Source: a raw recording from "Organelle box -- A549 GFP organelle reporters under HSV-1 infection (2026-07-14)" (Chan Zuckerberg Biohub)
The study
Live A549 human lung adenocarcinoma cells, each well carrying one GFP-tagged organelle marker, were left uninfected or infected with mCherry-tagged herpes simplex virus 1 at MOI 3 and imaged on a spinning-disk confocal.

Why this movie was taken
It is one of 17 uninfected control fields for this marker (wells A6 and B6), for comparison with 32 infected fields (wells C6 and D6). It was not chosen for what it shows and may be uneventful. Top left: GFP-tagged ATP1B3, a plasma membrane marker, as a maximum projection that may not span the cells' whole depth. Top right: label-free phase, one plane. Bottom left: the virus's mCherry, which fills infected cells, one plane; no virus was added here. Bottom right: Hoechst (DNA), one plane. Seven frames, at 0, 3, 6, 9, 12, 15 and 18 h after virus was added to the infected wells; 0.351 µm per pixel. Fluorescence is shown at fixed contrast with gamma 0.7, and the brightest parts can saturate. Bleaching, drift and focus are uncorrected. Cells can move, divide or detach unseen between frames.

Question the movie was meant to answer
Without virus, what do the ATP1B3 signal, the cells and their nuclei look like over 18 h, and does anything change?

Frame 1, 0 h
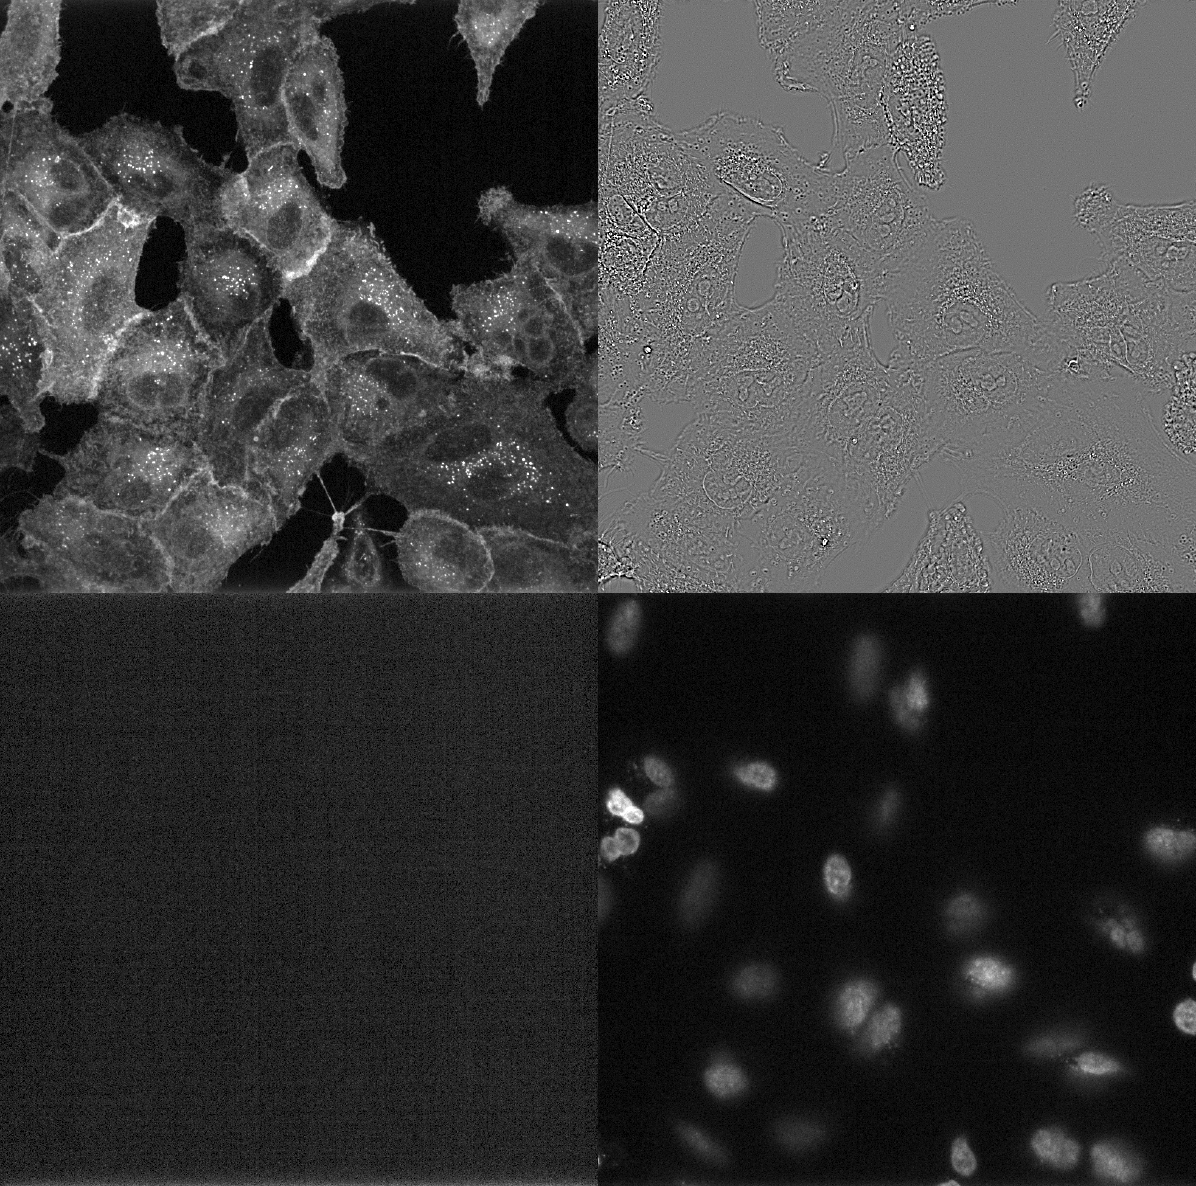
These A549 cells, a lung adenocarcinoma line, are spread as a patchy epithelial sheet and carry GFP on ATP1B3, the β3 subunit of the Na,K-ATPase. In other work, the β subunit pairs with the catalytic α subunit in the ER and helps the pump fold and reach the surface; the β1 and β2 isoforms also act in adhesion (PMC12040271), which is less clear for β3. The pump then exports three Na⁺ for every two K⁺ imported, sustaining the ion gradients that set membrane potential and cell volume. HSV-1 remodels membranes and rounds cells, so this virus-free field shows how much marker and shape change the cells make on their own.

At the start, ATP1B3 outlines the cells and is strongest along many contacts, where two membranes abut and may overlap in projection. It also marks fine edge protrusions, including thin processes radiating from the tip of a narrow cell across a gap. Bright puncta cluster beside many nuclei, probably endosomes or lysosomes carrying internalised pump, though Golgi-derived carriers are possible; expression differs between cells. Most nuclei are oval with textured chromatin, and dimmer ones may lie outside the Hoechst plane. A few small, very bright nuclei at one edge could be condensed, dying cells. No mCherry rises above background, as expected without virus, and open spaces, about a quarter of the field, leave room to migrate and divide.

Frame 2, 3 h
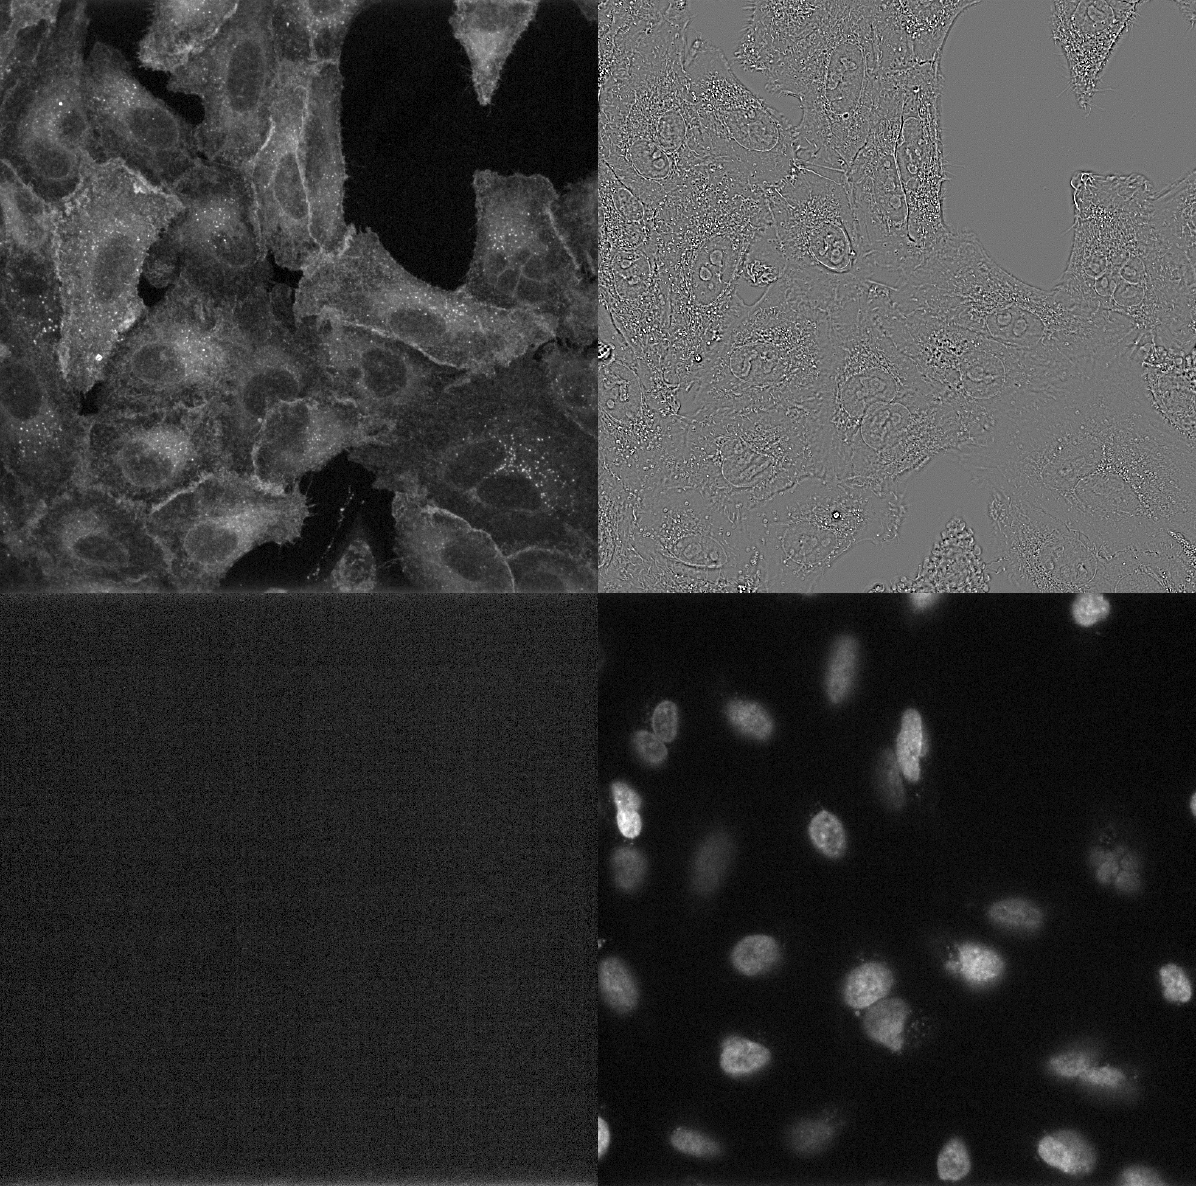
Over these three hours the sheet stays alive and rearranges by crawling and spreading, a sizeable baseline of movement without virus. Cells extend into most of the small gaps, which shrink, and the blob-like protrusion at the edge of the large gap is replaced by a broad front, as actin-driven lamellipodia would produce. The thick, granular cell near the top now appears flatter and longer, with ATP1B3 marking a long contact beside its neighbour.

The lower gap is the exception: the narrow process with radiating fibres is gone from it and the gap has grown by about a third. A beaded ATP1B3 trail remains, probably membrane from retraction fibres torn off as the process withdrew.

Puncta are dimmer and about half as dense across the cells, while outlines persist and the typical cell signal falls by about a fifth. Endosomal cargo may have been recycled or degraded, but bleaching or focus could contribute. Many nuclei look brighter, perhaps from further Hoechst uptake or better focus. The bright nuclei at the edge are less intense, with smooth oval outlines, which weakens my earlier suggestion of dying cells. mCherry remains at background.

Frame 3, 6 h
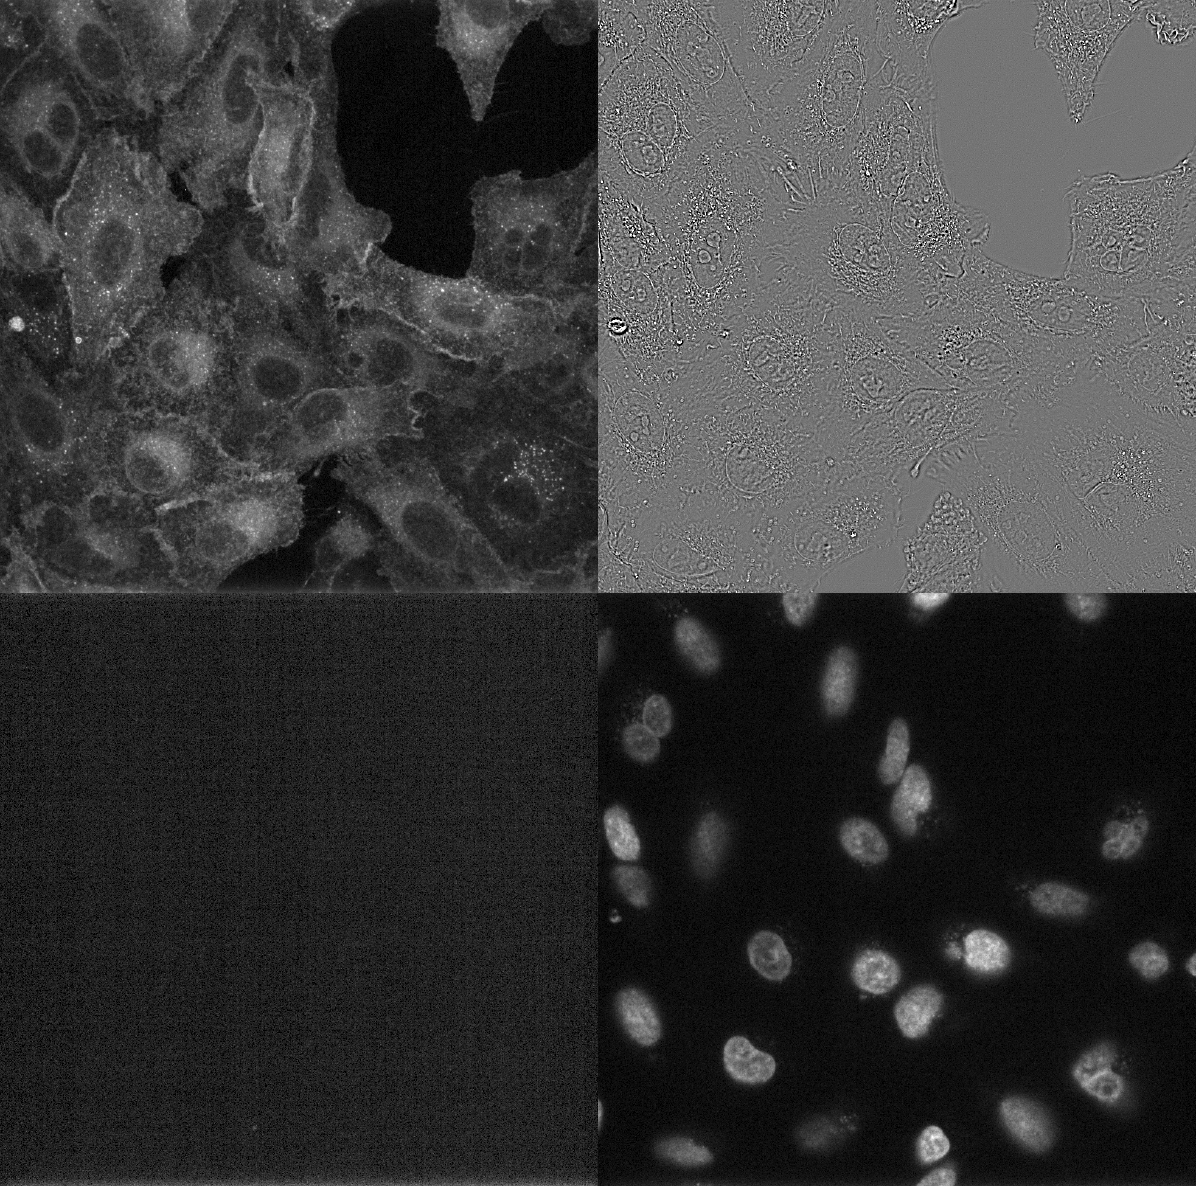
The cells keep migrating, closing small spaces and slipping past one another without virus. The small gaps toward the top left have largely closed, the lower one is narrower and its beaded membrane trail has mostly gone, and a cell pushes a rounded lobe into the large gap, probably a lamellipodium. Two overlapping nuclei near that gap now lie end to end, so their cells probably shifted; no mitotic figure is visible.

ATP1B3 contact lines are fainter in places, as contacts remodel or cells flatten, though bleaching could add to this. Puncta still crowd one nucleus at lower right and surround another in a large cell at left, so the earlier loss was not uniform.

Multilobed, paired and indented nuclei occur here uninfected, so such shapes alone do not indicate HSV-1. Small Hoechst specks beside several nuclei may be dye in lysosomes. A round ATP1B3-bright body with a Hoechst speck at the left could be an apoptotic fragment. mCherry stays at background.

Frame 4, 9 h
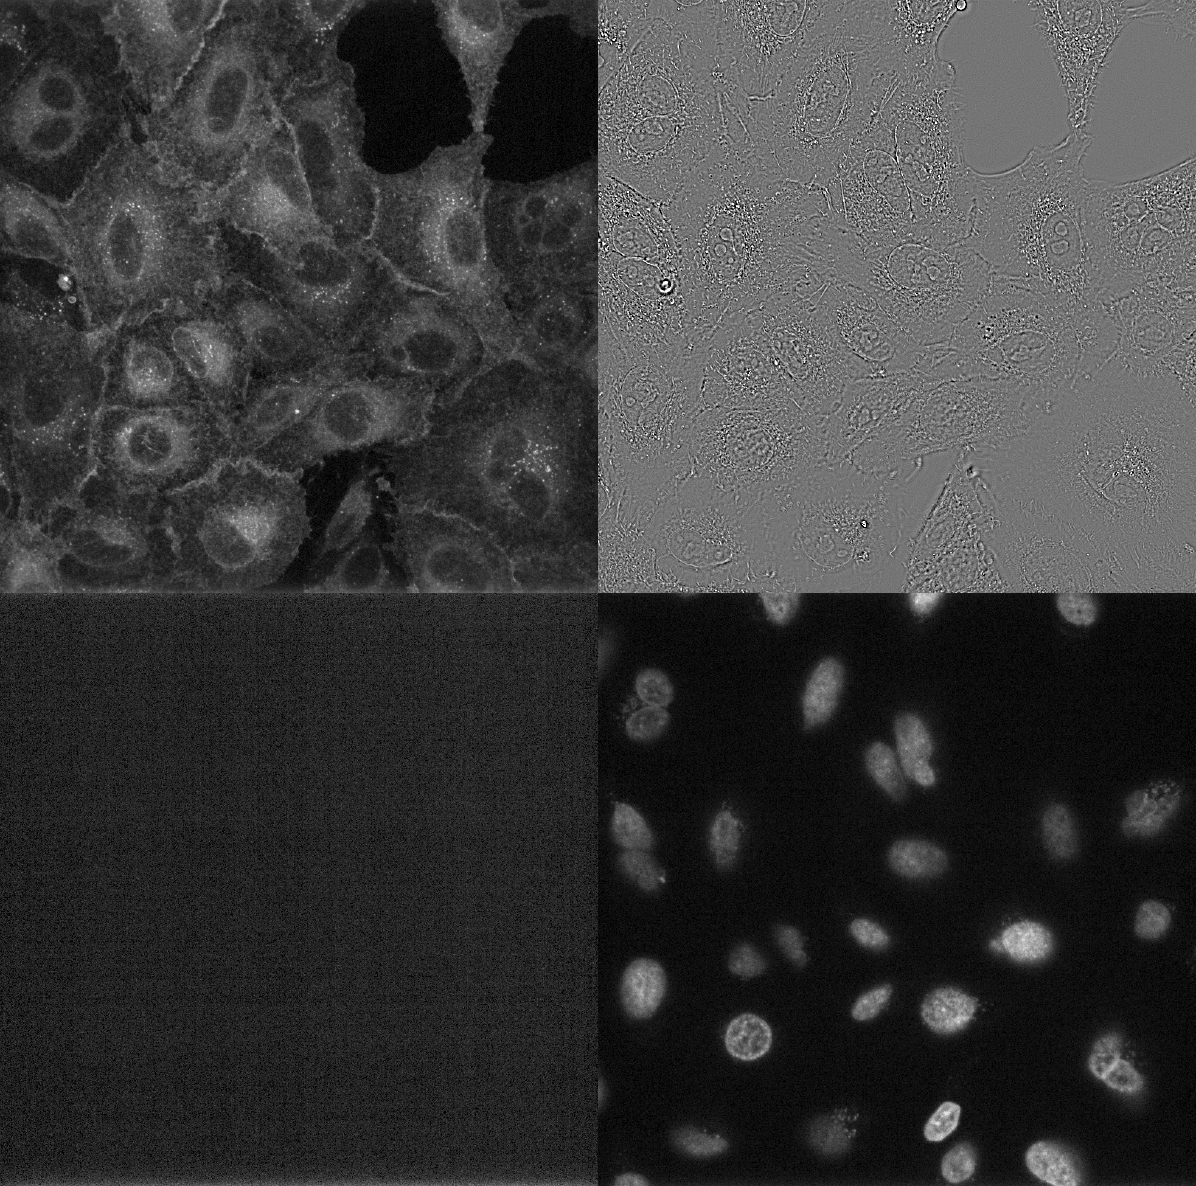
Cells are still proliferating without virus: two division events probably fell between these frames. Two full-sized central nuclei are gone, and near their places lie two pairs of nuclei with roughly half the parental area (about 150-190 µm² each). ATP1B3 outlines the dimmer pair as compact neighbouring cells, as expected of daughters re-spreading after mitosis, though no mitotic figure was caught. Nearby, a formerly indented nucleus is now round, with coarse strands and a chromatin rim, possibly early prophase; ATP1B3-bright lines cross it, probably folds of its envelope.

Migration also continues. The elongated cell below the large gap has turned and spread into it, carrying its nucleus forward by more than 20 µm. It now meets the tapered cell above, splitting the gap in two. The end-to-end nuclei lie side by side, so their cells slipped past each other again.

A few ATP1B3 contact lines look clearer, but across the field contacts stand out no more than three hours ago and the cell signal has slipped slightly further. The change is therefore local, as contacts remodel, rather than a recovery. Puncta still cluster beside the nuclei of the large lower-right cell, and mCherry remains at background.

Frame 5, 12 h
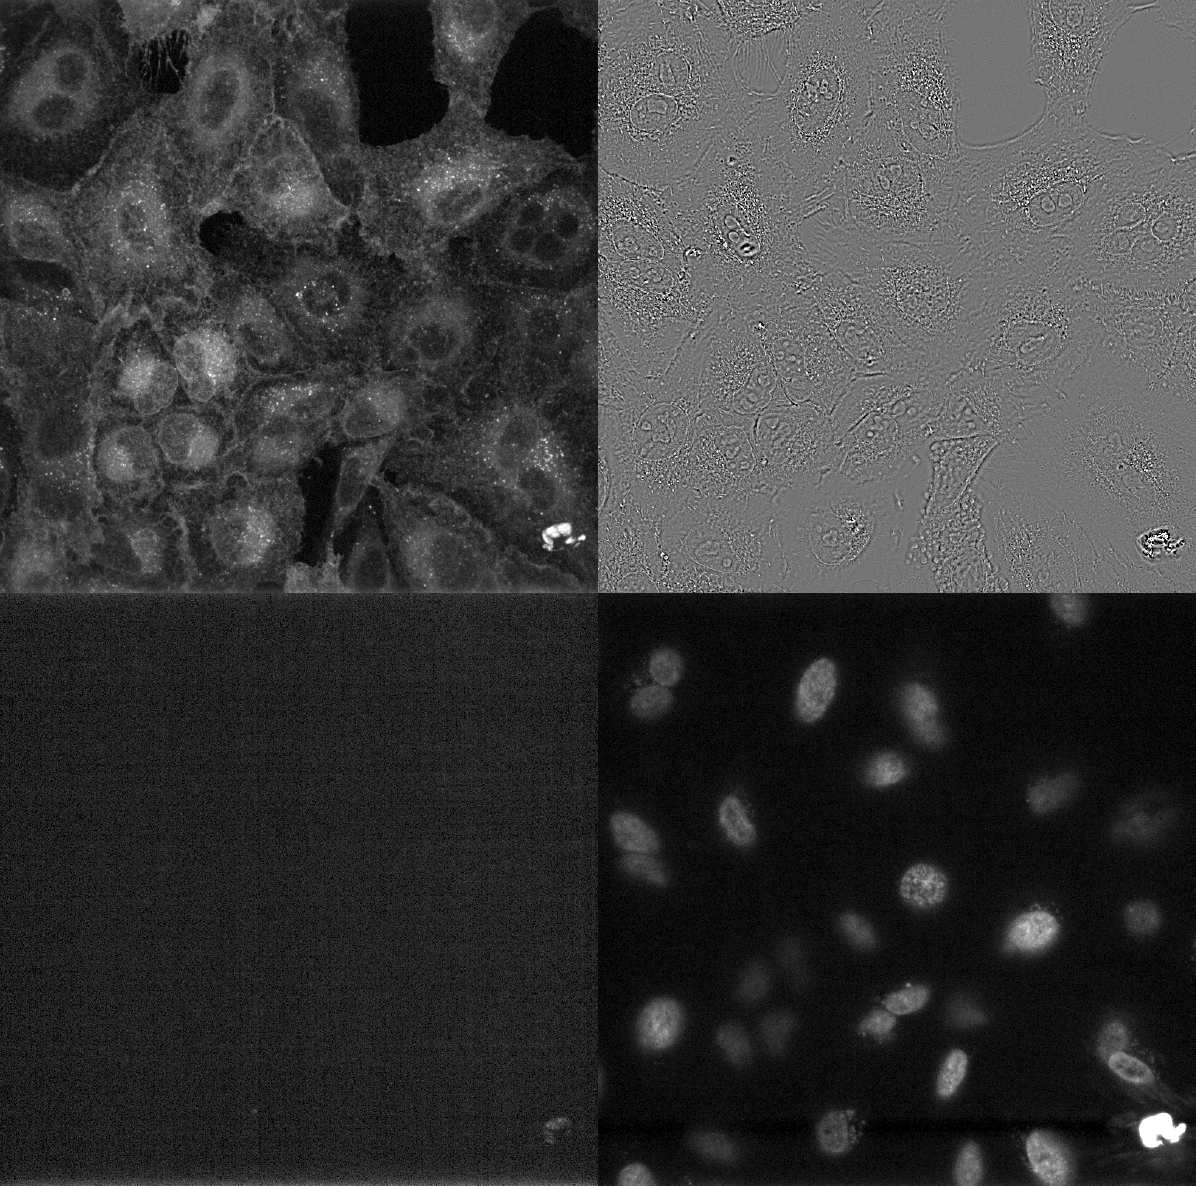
The nucleus with coarse strands and a chromatin rim has been replaced by two smaller nuclei in compact, ATP1B3-outlined neighbours, supporting the prophase reading. With the earlier daughter pair, they form a four-cell cluster. Their Hoechst is faint, perhaps because these nuclei sit above the single plane in cells that have not fully flattened. A second division is likely nearby, where three smaller nuclei lie in place of one full-sized and one small nucleus. A central oval nucleus has become round and coarsely granular, with bright ATP1B3 puncta around it, possibly as chromatin begins to condense.

Migration continues: the bridge across the large gap has widened. Cells also give ground. At the top, a cell has pulled back, leaving ATP1B3-lined retraction fibres, membrane tethers still held at old adhesions, across a new space, and a second space has opened between cells near the centre. These openings offset the filling elsewhere, so total open space has barely changed. ATP1B3 puncta are prominent beside several nuclei, consistent with continuing endosomal traffic.

A dense clump has appeared at lower right, probably dead-cell material or debris. Its saturating ATP1B3-channel and Hoechst signals suggest that its faint mCherry-channel signal is autofluorescence or bleed-through, not infection; the cells remain at background.

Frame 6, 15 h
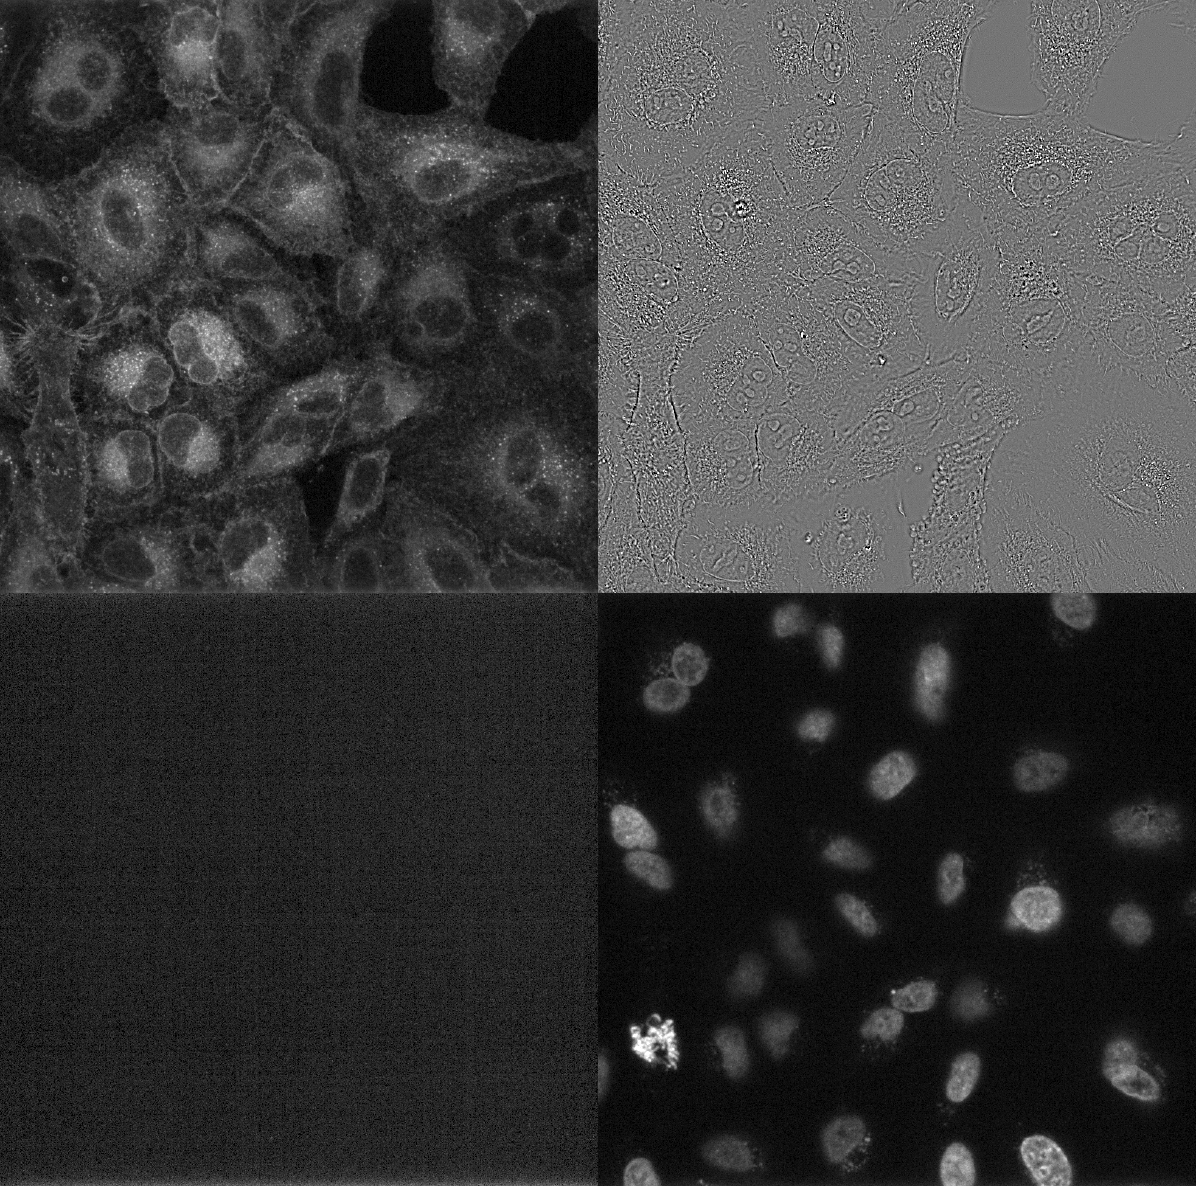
Division continues without virus, and this frame catches the first clear mitotic figure. At lower left, an oval nucleus has become a ragged ring of intensely Hoechst-stained chromosomes, probably prometaphase. Its cell has narrowed, leaving ATP1B3-marked retraction fibres at its upper end, as expected when adhesions disassemble for mitotic rounding, although it is still elongated; no nuclear outline remains in ATP1B3, consistent with envelope breakdown.

The granular central nucleus is gone, and two smaller nuclei lie on either side of its place, supporting the prophase reading. Near the top, three small nuclei replace one large one, so at least one division is likely. The cell that had pulled back there may have been rounding for mitosis, or may simply have re-spread and brought one of these nuclei into view; its nucleus was not visible earlier, so the parentage is open.

Neighbouring cells have closed the central gap and the retraction space, and the large gaps have narrowed. ATP1B3 is concentrated beside nuclei in the four-cell cluster, probably in Golgi or recycling endosomes. Both parent cells already had such a bright patch before dividing, so the pool was probably inherited. The clump and its mCherry-channel signal vanished together, supporting loose debris rather than infection.

